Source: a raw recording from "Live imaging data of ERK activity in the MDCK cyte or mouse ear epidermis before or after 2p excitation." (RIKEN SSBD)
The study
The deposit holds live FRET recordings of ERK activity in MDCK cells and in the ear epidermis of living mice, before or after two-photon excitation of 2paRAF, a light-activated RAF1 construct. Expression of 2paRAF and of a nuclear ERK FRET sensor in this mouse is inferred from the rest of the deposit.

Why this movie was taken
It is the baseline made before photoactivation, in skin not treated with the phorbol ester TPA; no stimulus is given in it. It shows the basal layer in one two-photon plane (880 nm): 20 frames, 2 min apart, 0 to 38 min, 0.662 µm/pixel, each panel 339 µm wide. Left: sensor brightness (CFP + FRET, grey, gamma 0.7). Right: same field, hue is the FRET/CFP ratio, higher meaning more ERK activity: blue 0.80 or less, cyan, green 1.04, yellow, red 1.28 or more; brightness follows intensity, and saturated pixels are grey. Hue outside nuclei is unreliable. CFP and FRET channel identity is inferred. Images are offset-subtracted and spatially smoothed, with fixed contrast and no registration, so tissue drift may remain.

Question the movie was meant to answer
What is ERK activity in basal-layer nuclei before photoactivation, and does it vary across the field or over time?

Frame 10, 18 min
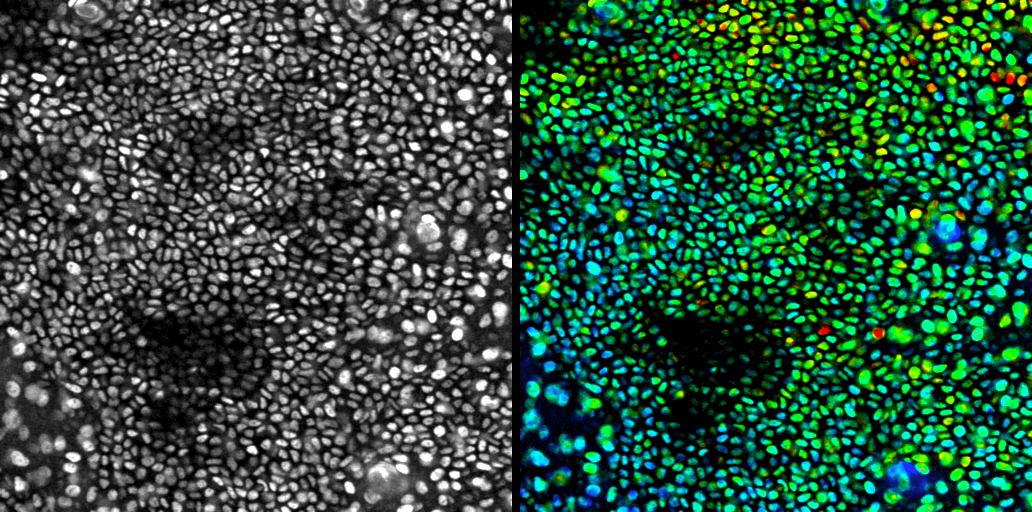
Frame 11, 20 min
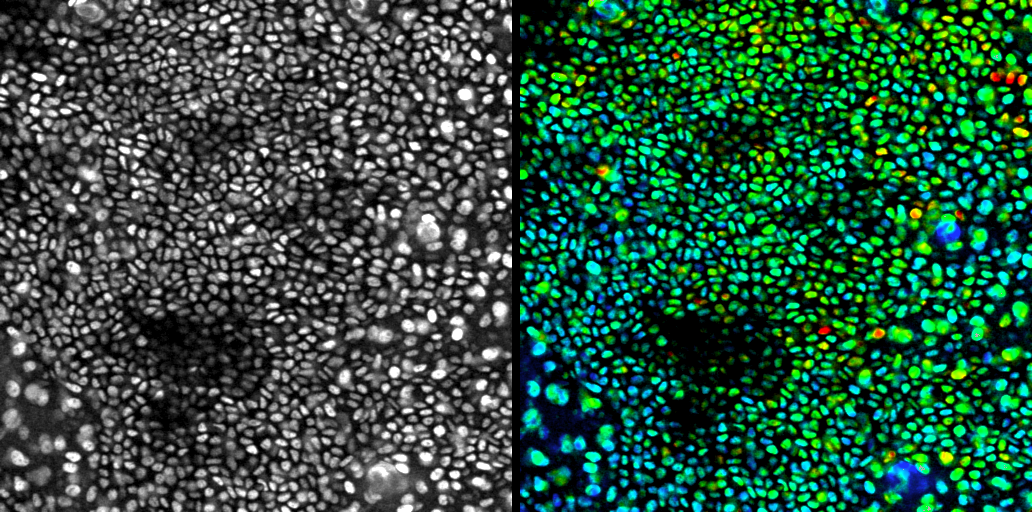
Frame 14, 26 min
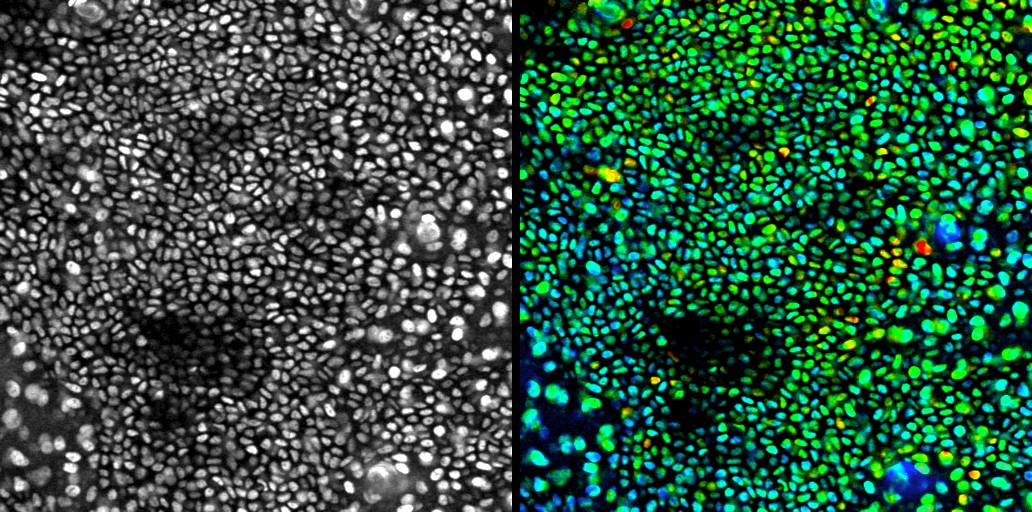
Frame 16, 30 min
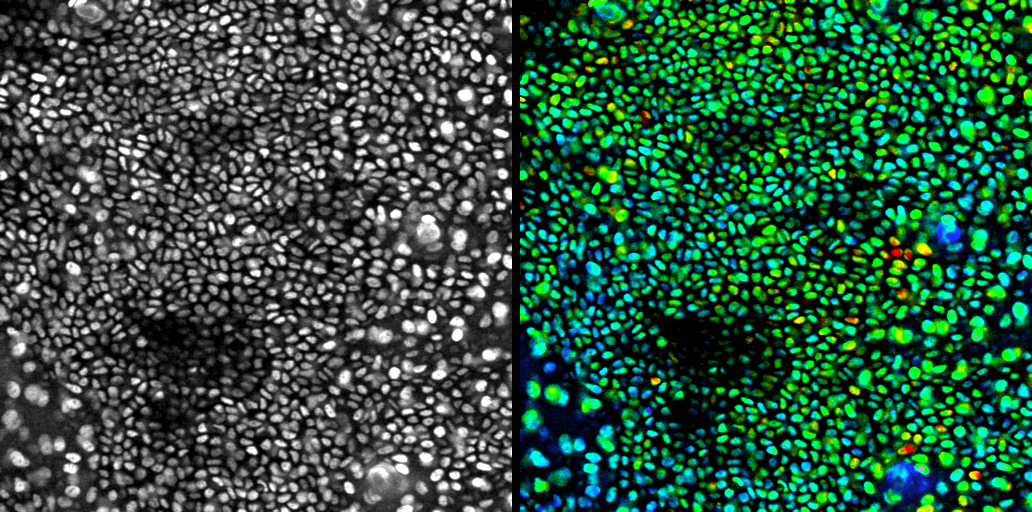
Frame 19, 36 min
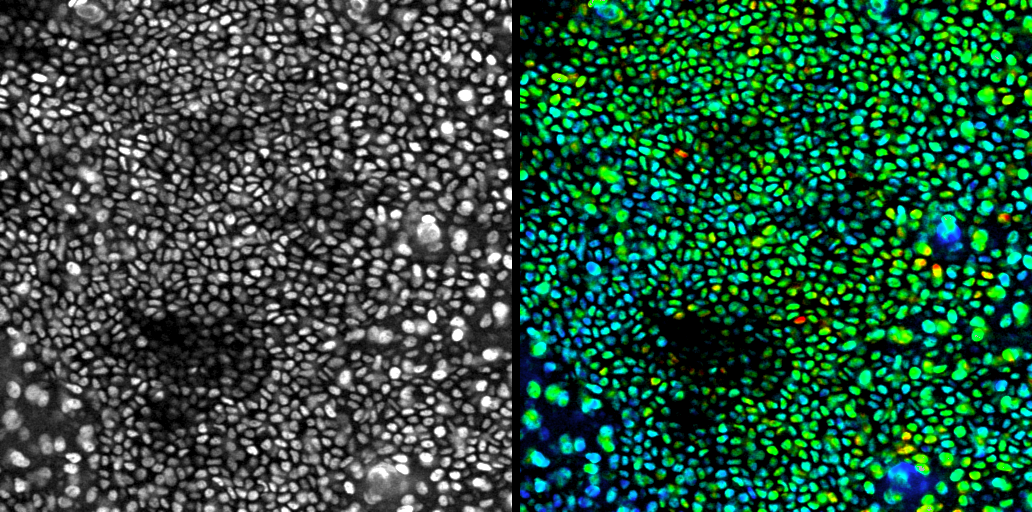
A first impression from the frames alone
ERK activity seems to travel around the follicle rather than away from it. Frames: a round nucleus on one flank of the follicle is raised at 18-20 min. The next flank nucleus rises at 22-24 min and peaks at about 26 min. Two nuclei just outside it peak at 28-30 min, and nuclei further round the same side are high at 32-34 min, with one still raised at 38 min. Peak positions shift in one rotational sense over roughly 15-20 min while nuclei stay in place. The notes call this staggered switching without outward spread, but not an arc. Known: EGFR-ligand relay normally gives radial bursts in mouse ear. Inference: relay may be guided along a ring of responsive or ligand-producing perifollicular cells, with refractory cells behind blocking its return. Against it, another nucleus across the follicle is active at 18-20 min, a far-side nucleus is high at 36 min, and few cells are involved, so a chance order is possible.

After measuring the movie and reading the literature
Activity clusters beside one follicle; circling is unproven
In resting mouse ear skin, 16 of 61 nuclei near one probable hair follicle pulsed ERK signalling within 20 minutes, and 10 of them fit an order around its side, but equally ordered groups occur elsewhere in the movie, so circling is not shown.

The test that matters came out against the claim that ERK activity circles the follicle. Groups of pulses elsewhere in the same movie are often as well ordered around an arbitrary point (centre p 0.12-0.64 for rotation, 0.065-0.33 for the best arc count). Only one follicle shows it: a second probable follicle does not, nor do structures in the one other movie, itself a weak comparison.

What is seen is narrower but sound. Basal nuclei beside one probable follicle pulse in a staggered run: upper-left flank at 18-20 min, left at 26-30, lower left at 32-34, and lower right still rising at the end. Of 61 nuclei within 45 um, 16 peak from 18 min, more than at any of 20 spaced comparison centres. Drift, bleaching and repeated adjacent frames do not explain it. The movie is a single plane without projection; smoothing could blend touching nuclei but not make a run this long.

Within that group, 10 of 16 late responders fit an arc to within 4 min. Shuffled times rarely do as well even with start and sense free (p 0.002), and the fit survives moving the centre. But nearby nuclei pulse together in this tissue, which shuffling ignores. A looser pulse threshold drops R2 from 0.67 to 0.27, and some fits reverse the sense.

A small burst starting beside the follicle, seen as an arc along its flank, is my leading account at about 45%, without an established source. The best candidate nucleus is not significant after correction (p 0.096), and simulated bursts from three candidates reach the observed order in only 1-39% of runs. A simple point source also fits worse than rotation. These results favour circling over a tidy radial burst, though not over chance among clustered pulses (30%). Guided circling stays at 20%. My neighbour-step test proved too weak to count either way. Continuation of the top-edge burst is unlikely, since it fades before a separate rise near the follicle.

The nearest known result that I opened is Hiratsuka et al. (PMC4337632): spontaneous radial ERK bursts in mouse ear, about half starting within 50 um of follicles, at 1.5 um/min, slower than fitted here. Only the possible circular order would be new. Ligand relay, refractory cells and guidance by the follicle are untested. The source paper was not found. Many follicles imaged for hours, faster and in several planes, would decide it.

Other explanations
1. Guided one-way travel around the follicle. About 20%. For: 10 of 16 late responders fit an arc (shuffle p 0.002 with sense and start free); R2 0.62-0.69 for centre shifts of 8 px; better than a simple point source in a check and in most burst simulations. Against: ordering not exceptional for this movie (centre p 0.12-0.64), absent at the second follicle, 6 of 16 do not fit, one partial turn only.

2. Locally correlated or independent pulses in chance order. About 30%. For: a check and a check centre tests; event picked by eye. Against: shuffle p 0.002-0.036 for arc count; marked local excess.

3. Continuation of the top-edge burst. About 4%. For: peak time rises with y over y<300 (rho 0.58-0.61). Against: that burst fades by y160-200, and a separate larger rise follows at y240.

4. Drift, focus, bleaching or repeated frames. About 1%. One plane cannot exclude a source above or below it.

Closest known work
PMC4337632 (Hiratsuka et al., eLife 2015), opened; passages read in checks, not the whole paper. Same: spontaneous, cell-to-cell ERK bursts in steady-state mouse ear basal layer, two-photon FRET, reach about 50 um, about 50% starting within 50 um of hair follicles. Different: radial, 1.5 um/min; the passages read mention no travel around a follicle. What is left as new is only a possible circular order at one follicle, which is not established.

PMC7935486 (abstract only): helical ERK activation along mouse cochlear duct; different organ and geometry.

PMC8548211 (abstract only): redundant EGFR ligands in ERK waves; bears on relay, not geometry.

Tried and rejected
- Shuffled times alone: too lenient, as neighbours pulse together; other centres in the same movie added. Those centres overlap, so p values are nominal.
- Neighbour step direction: no tangential bias, but calibration shows it cannot decide. Synthetic rotation with 4 min scatter gives 0.15 (5-95%: -0.17 to 0.45), observed 0.13, shuffled -0.32 to 0.37. I withdraw it as evidence against circling.
- Nucleus 626 as source: not significant after look-elsewhere correction (p 0.096).
- Radial spread from the follicle centre: r -0.04 to 0.44 at 40-50 um, up to 0.72 at 30 um with few nuclei; rho 0.42, p 0.13.
- Plane wave: usually worse than rotation; better in one six-nucleus subset (R2 0.90 against 0.87).
- Positive controls: synthetic rotation recovered at R2 0.74-0.91 for 2-4 min scatter; timing detects the top-edge burst (rho 0.30, p 0.0009, n=122).
- Not run: adjacent planes, faster sampling, more follicles, EGFR or ADAM inhibition; none is in the deposit movies available.
- Processing: single plane, no projection or time averaging in the movie. Supplied spatial smoothing could blend touching nuclei, but not create a sequence across tens of um. My three-frame smoothing shifts peaks by up to about 2 min. Ratios above 1.28 are clipped. The 38-min cut truncates the last peaks, and excerpting one run by eye could itself make an apparent order.

